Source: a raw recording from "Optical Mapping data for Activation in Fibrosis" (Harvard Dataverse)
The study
The collection holds optical recordings of electrical activation in paced atria from 7 animals, 3 controls and 4 with a history of persistent atrial fibrillation (AF), each paced from four sites, to map activation in control and AF hearts.

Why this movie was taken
It is one recording of that set, not chosen for what it shows. It views the epicardium of the left atrial roof of an isolated, perfused goat heart (G19012) after at least 6 months of induced persistent AF; any arrhythmia was shocked away before pacing. Dye: di-4-ANEPPS (voltage); blebbistatin suppresses contraction. Pacing is from the 'bottom' (AV-groove side) electrode, which may not match the screen side: regular S1 beats every 500-600 ms, then one premature S2. Stimulus times and coupling are unknown; estimates from the signal put the last S1 beat near 100 ms and S2 near 350 ms after movie start. Left: raw fluorescence. Right: same field, -dF/F against the first 40 ms, -0.4% (black) to 4.2% (white), brighter = depolarised, Gaussian-smoothed. Dim areas are noisy; drift and motion are uncorrected. Field 17 x 17 mm; 500 frames, 2.00 ms each (4 camera frames averaged), a 1 s excerpt (3.470-4.470 s) of an 8 s recording.

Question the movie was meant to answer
When, where and in what pattern does the mapped atrial surface depolarise and recover during a regular beat, a premature beat and whatever follows?

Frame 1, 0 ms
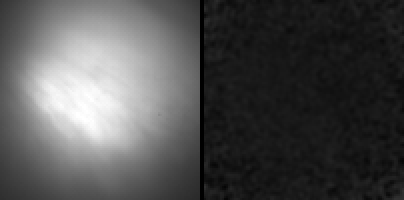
The left atrial roof is a thin sheet of myocytes, bundled into strands and joined end to end by gap junctions. When a pacing electrode brings nearby cells to threshold, sodium channels open, the membrane depolarises within a few milliseconds, and current flowing through the junctions excites the next cells. Calcium current then sustains a plateau until potassium currents repolarise the cell, and sodium channels must recover before it can fire normally again. In other work, months of AF shorten atrial action potentials and refractoriness, and fibrosis can separate bundles, slowing conduction across them. The regular S1 beat tests propagation through rested muscle; the premature S2 tests tissue that may be only partly recovered, where slowing, block or re-entry could appear.

At this moment the atrium appears to be at rest between beats: di-4-ANEPPS reports no depolarised patch or wavefront, only low, even noise that is coarser where fluorescence is weak. Because these first 40 ms define the baseline, the even signal argues against a travelling wave but cannot measure resting potential. Oblique streaks in the raw fluorescence probably follow superficial muscle bundles, a likely axis of faster conduction, though uneven illumination and surface texture contribute too.

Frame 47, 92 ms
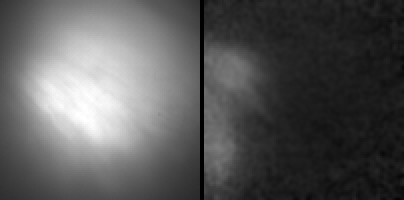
The atrium stays at rest until about 76-78 ms; by 92 ms the regular beat has entered the mapped roof in two steps. Myocytes at the lower part of the entry margin begin to depolarise first, from about 78 ms, and for some 10 ms this patch brightens slowly while its edge creeps only 2-3 mm inward. From about 86-88 ms a second lobe appears on the same margin, near the upper end of the oblique streaks; it depolarises faster and by 92 ms has overtaken the first, its edge lying 4-5 mm in. The wave probably entered from paced tissue beyond that edge, and the timing fits the estimated last S1.

The two inlets behave differently. Around the lower one, half-amplitude depolarisation moves inward at only about 0.3 m/s, perhaps because current must cross strands there, because coupling is poor, or because the wave rises slowly from deeper muscle; the dim margin and light scattered from outside the field could also slur it. The upper lobe enters where the streaks begin and sends a faint tongue along them, which supports the streaks marking muscle bundles, where end-to-end coupling favours faster spread. Fibrosis between bundles is possible but not shown.

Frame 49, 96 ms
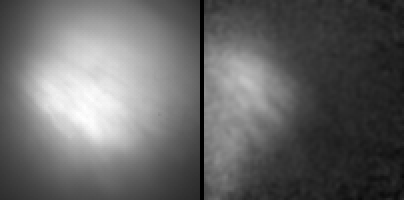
The regular beat is spreading through the roof as one connected wave, fastest along the oblique muscle bundles. The upper lobe's leading edge advances about 3-4 mm in 4 ms, an apparent speed near 0.8-1 m/s, while the lower lobe gains only about 1 mm. Speeds this high fit brisk sodium current and good end-to-end coupling in rested muscle, although a blurred edge, or excitation rising from deeper muscle, can inflate surface speed.

The front breaks into parallel fingers aligned with the streaks, strengthening the bundle interpretation. Neighbouring strands probably fire slightly out of step because side-to-side coupling is weaker; fibrosis could widen that lag, but strands at different depths could look similar.

Myocytes between the two lobes also depolarise by 96 ms, which argues against lasting block there. Behind the front the signal is still rising, while the far side of the roof remains near rest; its slight lift could be scattered light or early subsurface activation.

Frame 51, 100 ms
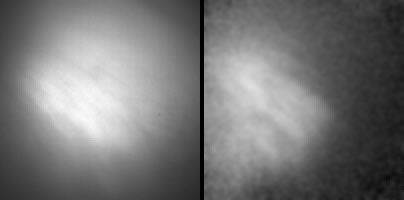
The atrium now shows direction-dependent conduction clearly: the wave runs along the muscle bundles while its upper flank, lying parallel to them, hardly moves sideways. The leading tip advances about 3.4 mm in 4 ms, again near 0.85 m/s, and the lower part of the front, slow before, gains a similar distance, so the two lobes now share one blunt front crossing the strands. Current probably passes easily through end-to-end junctions but weakly between neighbouring strands. Ordinary fibre anisotropy could explain this; fibrosis might sharpen the flank but is not needed.

Behind the front, strands brighten as more cells complete their upstroke. A dimmer band still separates two strands, but its cells reach half their own amplitude within about 1 ms of their neighbours, so it marks a locally weaker voltage signal rather than delay or block.

Beyond the upper flank, the signal lifts faintly and broadly without an edge, which suggests deeper or early depolarisation, though scattered light could contribute. The lower far corner remains near rest.

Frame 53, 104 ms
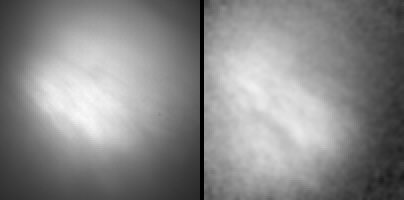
The regular beat is now recruiting most of the roof, and the muscle beyond the upper flank is joining in a different way from the bundles. Along the bundles the front still travels as a wave, gaining roughly 2.5-3.5 mm in 4 ms (about 0.7-0.9 m/s, little slower than before), though its edge has become more diffuse. Its lower part fills most of the margin that was near rest.

Beyond the flank, voltage signal rises over several millimetres almost together, with no edge moving sideways out of the bundles; the step at the flank stays in place and fades as its far side catches up. The rise is at least as large as in the already bright strands, so scattered light alone now looks less likely. It is also slower, about 8-10 ms from a fifth to four-fifths of peak against 5-6 ms in the bundles; optical upstrokes slur when cells in the sampled depth fire out of step (PMC6798176). Deeper myocytes are probably firing beneath a later surface layer, or a broad front is arriving by another route; faint oblique strands emerging there suggest that superficial muscle is starting to follow. The flank marks a delay of only about 3 ms, not lasting block.

The dim band between strands brightens in step with its neighbours, again favouring weaker local signal. Only the far margin, especially its lower corner, stays near rest.

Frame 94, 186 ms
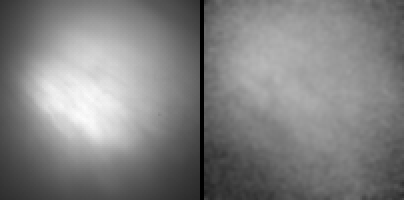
The mapped roof has finished activating and is now repolarising. By 118 ms depolarisation has reached the far margin, with only its lower corner still weaker, and the muscle beyond the upper flank has nearly matched the bundles. This confirms delay rather than lasting block.

From then on the voltage signal falls with no flat plateau: almost at once in the lower roof, more slowly at first in the upper roof. Potassium currents are probably outweighing a modest calcium current. AF remodelling is known to reduce that current (PMC4795605), but this shape need not come from it, because control roofs recorded in the same set also fall without a plateau.

Recovery is gradual and uneven. The lower corner on the entry side has lost half its signal by about 168 ms and keeps only about 30% of peak at 186 ms, while the central bundles and upper roof keep more than half. Nearly the whole roof fired within about 16 ms, so early activation cannot explain a lead this large; action potentials are shorter in the lower roof, about 70 ms to half recovery in that corner. Drift in the dim margin could exaggerate the very edge.

The dim band stays visible until about 172 ms, favouring weaker local signal over late firing.

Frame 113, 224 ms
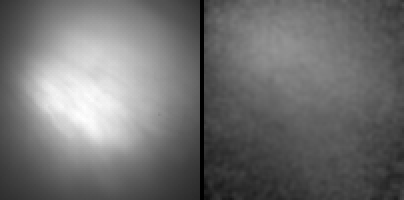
Repolarisation continues across the whole roof and is becoming more clearly graded: the lower muscle recovers first and the upper roof last. Between 186 and 224 ms, low voltage signal extends from the lower entry-side corner across the oblique bundles, while a broad upper region stays partly depolarised, still near 60% of its peak. The slow, diffuse boundary probably reflects neighbouring cells reaching recovery at different times as potassium currents outweigh inward current, rather than a conducted wave.

Activation order does not explain this pattern. The lower far side was among the last muscle to fire, yet it now recovers ahead of the upper entry side. Even in well-lit muscle, the lower roof reached half recovery near 180 ms, about 85 ms after it fired, while the upper roof, which fired only 1-2 ms later, has not yet reached it. Action-potential duration therefore differs between regions; drift could still exaggerate low values near the dim margins.

If voltage recovery tracks sodium-channel recovery here, the upper roof should stay refractory longest. No new depolarisation appears, so the later S2 must test whether that difference persists.

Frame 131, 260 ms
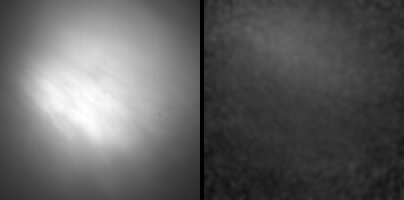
The roof is now in late repolarisation, and the last muscle to recover has narrowed to an oblique band. Between 224 and 260 ms, the lower roof settles into a low, nearly uniform voltage signal close to baseline, while the upper region loses very roughly half of what remained. The far upper corner fades too, so the last-recovering muscle is this band rather than the whole upper roof.

The band runs parallel to the bundles, beyond the slow-conducting flank. It reached half recovery near 242 ms, about 60 ms after the lower bundles, although it had fired only 1-2 ms after them, so longer action potentials, about 140 ms against 85 ms to half recovery, account for nearly all of its lateness. Strong end-to-end coupling may even out repolarisation along strands while allowing differences across them; deeper muscle could also contribute to the signal.

The fading is gradual, with no new upstroke. If S2 comes near 350 ms, most cells should have repolarised, although sodium-channel recovery could still lag in this band.

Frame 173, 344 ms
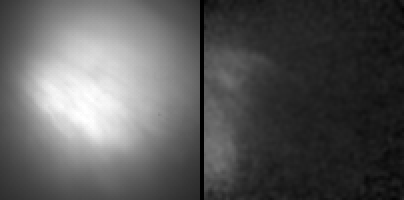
The roof finishes recovering from the regular beat, then the premature S2 reaches it. The oblique band is the last to fade, almost gone by 302 ms, and by 316-326 ms the signal is low and even. The lower roof also falls slightly further, so its repolarisation was not quite complete at 260 ms.

From about 328-332 ms, myocytes at the lower part of the original entry margin depolarise again. As in the regular beat, this patch grows slowly for about 10 ms and stays within 2-3 mm of the margin; the upper lobe follows from about 338-340 ms and by 344 ms sends a tongue along the bundles, its faint tip about 6 mm in. The repeated entry side, order of the two inlets and timing between them favour a paced S2 using the same pathway over a spontaneous beat from elsewhere. It follows the regular wave by about 252 ms, so the entry muscle has regained enough sodium current to conduct. Slow spread at the lower inlet was also present in rested muscle, so it points to fixed structure or depth rather than incomplete recovery.

The upper flank again parallels the strands. The late-recovering band beyond remains unexcited, but this wave has barely begun to test it.

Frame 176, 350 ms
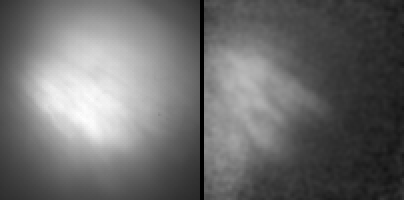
The premature beat conducts through the roof along the same oblique bundles as the regular beat, and lengthwise spread shows no obvious slowing. The leading tip advances roughly 5-6 mm in 6 ms, near 0.9 m/s, close to the regular beat's 0.85 m/s. Sodium channels and gap junctions are therefore probably supplying enough current along these strands, although faint edges and excitation rising from depth make the speed approximate.

Parallel fingers run ahead of less depolarised tissue between them, so neighbouring strands fire a few milliseconds apart, as expected if side-to-side coupling is weaker. A dim pocket between two fingers could be a brief lag or weaker local signal; lasting block cannot be judged yet. The lower lobe gains only about 1 mm, but it also lagged early in the regular beat, so prematurity need not explain this.

The upper flank again stays nearly parallel to the strands. Beyond it, the signal lifts only slightly and without an edge, from early deep firing or scattered light, so the late-recovering band remains largely untested.

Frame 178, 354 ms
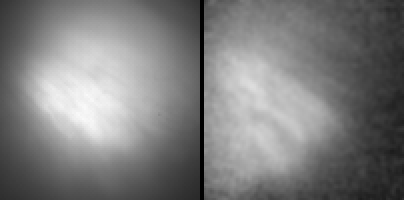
The premature beat now takes over most of the lower roof as one connected wave and begins recruiting the late-recovering muscle beyond the upper flank. The separate fingers merge into a blunt front within 4 ms, and the space between the two lobes fills. The tip gains roughly 3.3 mm, about 0.8 m/s, though its diffuse edge makes this approximate. Half-amplitude depolarisation advances along the bundles at close to 1 m/s, as at the same stage of the regular beat, so prematurity is not slowing it here.

Beyond the flank, voltage signal rises broadly without an edge moving sideways, and a faint oblique strand emerges, much as in the regular beat and at a similar stage. Deeper myocytes are probably firing first, or a broad front is arriving by another route. The late-recovering band has therefore begun to respond, which argues against complete block, although full excitation is not yet shown.

The dim pocket brightens in step with its neighbours but stays relatively weak, again favouring weaker local signal. The far margin remains near rest.

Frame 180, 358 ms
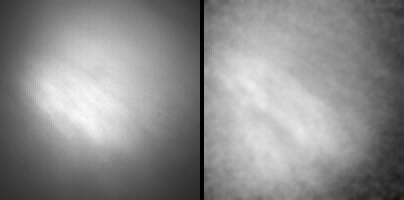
The premature beat is now recruiting nearly all of the roof, including the late-recovering muscle beyond the upper flank. There, voltage signal climbs across several millimetres within 4 ms and oblique strands stand out more clearly, so most of this muscle is probably excitable again and lasting block is unlikely. The rise again comes without an edge creeping sideways from the bundles, as in the regular beat. This repetition favours a fixed route, through deeper muscle or from another side, over a detour created by prematurity.

Along the bundles, the diffuse tip gains roughly 3 mm, about 0.7-0.9 m/s, close to the regular beat here. Muscle reached so far fires about 252-253 ms after it fired in the regular beat, almost wherever it lies, so premature slowing amounts to no more than a millisecond or two across the roof.

The dim band between strands sharpens as its neighbours complete their upstrokes. Its return in both beats, with no lag, suggests a fixed structural or signal difference rather than premature block. Only the far margin, especially its lower corner, remains near rest.

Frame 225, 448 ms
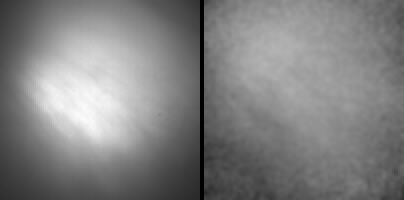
The premature beat has now excited the whole mapped roof, and the muscle is repolarising from the lower entry side upward. By 372 ms depolarisation has reached the far margin, including most of its lower corner, and the muscle beyond the upper flank has nearly matched the bundles, so S2 leaves no lasting block in view. Each part of the roof fired about 252 ms after its regular beat, almost without variation, so conduction through the field was not measurably slowed.

Voltage signal then falls, at first slightly more slowly than after the regular beat: much of the roof drops to 80% of peak some 4-8 ms later. A little extra early inward current, or less outward current, could do this, but so could baseline drift. The lower entry corner leads from about 404 ms, and low signal spreads diffusely toward the bundles by 448 ms, while the upper and central roof stays partly depolarised. The regular beat showed much the same gradient at a similar delay after entry, which favours fixed regional differences in action-potential duration.

The dim band between strands persists until about 432 ms, again favouring weaker local signal. No new upstroke appears, so there is no sign of re-entry so far.

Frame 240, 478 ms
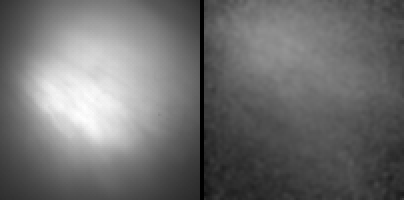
The premature beat is repolarising in much the same order as the regular beat: lower roof first, then the oblique bundles, with the muscle beyond the upper flank last. Between 448 and 478 ms voltage signal falls everywhere, and the low region extends from the lower entry corner across the bundles and lower far side. Its diffuse boundary shifts only a few millimetres in 30 ms, far slower than either excitation wave, so it probably reflects neighbouring cells repolarising at different times rather than conduction.

What remains is a partly depolarised oblique band parallel to the strands, while the far upper corner has already dimmed. The same muscle recovered late after S1, about as long after entry, so prematurity has not visibly reordered recovery. This strengthens the case for fixed regional differences in action-potential duration, since this muscle fired only a few milliseconds after the bundles in both beats.

The lower roof is low but not clearly at baseline; residual depolarisation or drift could explain that. No new upstroke appears, so re-entry remains unsupported.

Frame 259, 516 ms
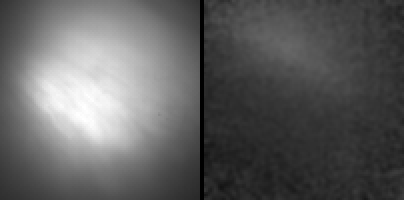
The roof is now in late repolarisation after the premature beat, and the last myocytes to recover again form an oblique band beyond the slow-conducting flank. Between 478 and 516 ms voltage signal falls steadily everywhere. The lower roof and bundles become low and nearly even, the far upper corner fades, and the band keeps only a weak remainder.

This stage comes about 185 ms after the wave entered, as it did for the regular beat. Other work often finds that premature beats have shorter action potentials. Here the time to half recovery is unchanged within a millisecond or so over most of the roof, about 144 ms in the band and 84 ms in the lower bundles after both beats. Persistent AF is known to blunt rate adaptation (PMC4795605), which could contribute, but S2 arrived after nearly full repolarisation, and two control roofs in this set shortened by only about 2-10 ms even at coupling near 170 ms, so AF is not needed to explain it.

The band's lower border stays diffuse and parallel to the strands, so recovery differs mainly across them, probably because weak side-to-side coupling evens out voltage less. An earlier stimulus might meet refractory muscle there, but this one did not block. No new upstroke appears, so the beat is ending without visible re-entry.

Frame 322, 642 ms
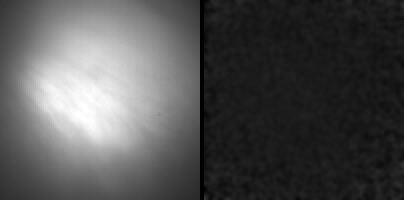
The roof completes repolarisation after the premature beat and then stays electrically quiet. The oblique band beyond the slow-conducting flank again recovers last: its voltage signal is faint at 536 ms, barely visible at 558 ms and even with its surroundings by about 600 ms. It was almost gone about 225 ms after entry in both beats, which supports a fixed regional difference in recovery. The lower roof also falls slightly further before levelling off, so its earlier remainder was probably residual depolarisation rather than drift.

From about 600 to 642 ms the signal is low and even, with no new upstroke more than 300 ms after S2 entered, so no re-entrant or spontaneous beat follows in view. S2 arrived after the roof had nearly recovered and did not block, so it left no obvious starting point for re-entry. If refractoriness lasts about as long as the 115-185 ms the muscle takes to recover four-fifths of its voltage, conduction near 0.9-1 m/s would give a wavelength of roughly 10-18 cm, far too long for a circuit within this field; slower conduction across strands would shorten it. An earlier stimulus could behave differently.

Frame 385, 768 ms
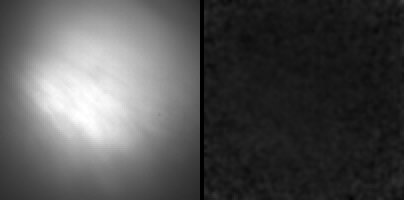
The left atrial roof stays at rest from 642 to 768 ms. Di-4-ANEPPS reports no upstroke or wavefront, only flicker that is strongest in the dim, noisy margins and does not travel from cell to cell. The late-recovering oblique band has merged with the muscle around it. The lower roof reads very slightly above the upper roof, by less than 0.1% against a beat of about 3%; this offset builds over more than 100 ms without an edge, so slight tissue movement or drift explains it better than depolarisation.

More than 430 ms have passed since S2 entered. A re-entrant wave circling just outside the field would probably have invaded this excitable muscle by now, so the quiet argues against sustained re-entry nearby as well as in view. There is also no sign of triggered firing, although afterdepolarisations too small to reach threshold could be lost in the noise. The myocytes are probably held near resting potential by inward-rectifier potassium current, which AF remodelling is known to increase (PMC4795605), while their sodium channels recover fully. Even after months of AF, then, this one premature beat did not restart arrhythmia here.

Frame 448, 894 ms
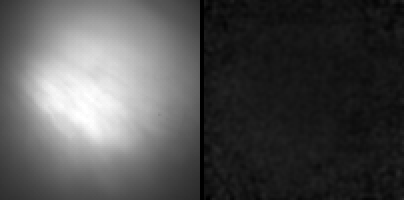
The left atrial roof remains at rest from 768 to 894 ms. Di-4-ANEPPS reports no upstroke, wavefront or regional depolarisation. The slight lifts and falls affect much of the field together and reverse from frame to frame, so they are better explained by illumination or recording noise than by myocytes changing voltage.

The quiet has now lasted about 550 ms since S2 entered, as long as a typical interval between regular beats. No regular paced beat has followed, so pacing has probably paused after S2, although a 600 ms interval would not yet have run out. No sinus or ectopic beat has reached this muscle either, so whatever natural pacemaker is active must be slower than this or not conducting here. With no incoming current, the myocytes probably sit near the potassium equilibrium potential, excitable but unstimulated. The longer silence strengthens the earlier conclusion that this S2 did not induce sustained re-entry.

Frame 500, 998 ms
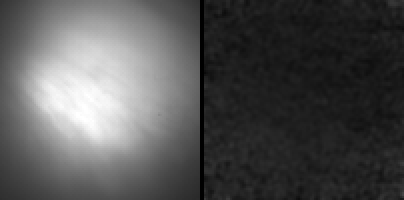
The left atrial roof stays at rest to the end of the movie, nearly 670 ms after S2 entered. Di-4-ANEPPS shows no upstroke or travelling front. The lower roof still reads very slightly above the upper roof, by about 0.1% and most clearly along the lower bundles, but this offset built up gradually over earlier quiet intervals, has now levelled off and has no advancing edge. Slight tissue movement or drift is more likely than myocytes depolarising, since either paced wave crossed the roof within some 30 ms. A small lift at the far upper corner in the last frame is too brief to interpret.

Even a 600 ms regular interval has now passed, so pacing very probably stopped after S2, and no spontaneous beat reached this muscle. Overall, both beats followed the same bundle-guided route with nearly identical timing and recovered last in the same oblique band, where action potentials are longest. Despite that uneven recovery, this S2 caused no lasting block or visible re-entry; earlier stimuli remain untested here.

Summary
The left atrial roof conducts as a sheet of bundled myocytes: sodium current fires each cell, gap junctions pass current onward, and potassium currents restore rest. The regular beat entered at the lower part of one margin from about 78 ms, where it spread slowly (about 0.3 m/s), then at an upper inlet from about 88 ms, ran along the oblique bundles at about 0.7-1.2 m/s, and reached the far margin by 118 ms. Muscle beyond the bundles' upper flank fired about 3 ms later, without an edge creeping sideways. Repolarisation led in the lower entry corner, half recovered by about 168 ms, and ended in an oblique band beyond that flank, almost gone by 302 ms. The premature wave entered from about 330 ms, 252 ms after the first. It used the same inlets in the same order, fired nearly every part of the roof 252-253 ms after its regular beat, filled the roof by 372 ms and recovered in the same order by about 600 ms. The roof then stayed quiet to 998 ms. Fixed tissue structure and regional action-potential differences probably shaped both beats.

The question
The movie answers the question clearly for activation and well for the order of recovery. Both beats entered at the same margin, waited about 10 ms at the lower inlet, advanced as fingers along the bundles and filled the roof (78-118 and 330-372 ms; the 350 ms frame shows the fingers best). Recovery ran from the lower roof to the oblique band (about 168-302 and 404-600 ms; 516 ms shows the band). Half recovery took about 85 ms in the lower bundles and 143 ms in the band after either beat. Exact recovery times at the dim margins are uncertain because of noise and drift. No premature slowing beyond a millisecond or two, lasting block, re-entry or later beat appeared through 998 ms. Without stimulus times, capture delay and exact prematurity remain unknown. Two control roofs from the set also lacked a plateau and had shorter action potentials (about 70-76 ms to half recovery after the regular beat), but single hearts at unmatched coupling cannot isolate AF effects.

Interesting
1. The same oblique band recovered last after both beats, because its action potentials are longer rather than because it fires later: it fires within 1-2 ms of the lower bundles but recovers about 60 ms after them. Two control roofs varied far less from place to place. The band could be vulnerable to block by an earlier S2. Confidence is high that the pattern repeats and comes from duration, low about whether ion channels, deeper muscle or AF remodelling cause it. Shorten S2 stepwise, pace from other sites and record with microelectrodes across the band.

2. Muscle beyond the upper flank depolarised broadly, with a slower upstroke and no sideways front, in both beats. Deeper bundles may excite the surface from below, or a wave may arrive from another side. Confidence is moderate that the route is not simple sideways spread, low about which route. Test with simultaneous endocardial mapping, transmural electrodes and upstroke-shape analysis, then fibre histology.

3. A dim band between strands returned in both beats, fading by about 172 and 432 ms. It fires with its neighbours but gives about 8% less signal, so block or delay there is very unlikely. Fat or fibrous tissue, or poorer dye signal, could explain it; fat is known between bundles on the human left atrial roof (PMC11993803). Confidence is low about cause. Compare with fat and collagen staining, and pace across the band.

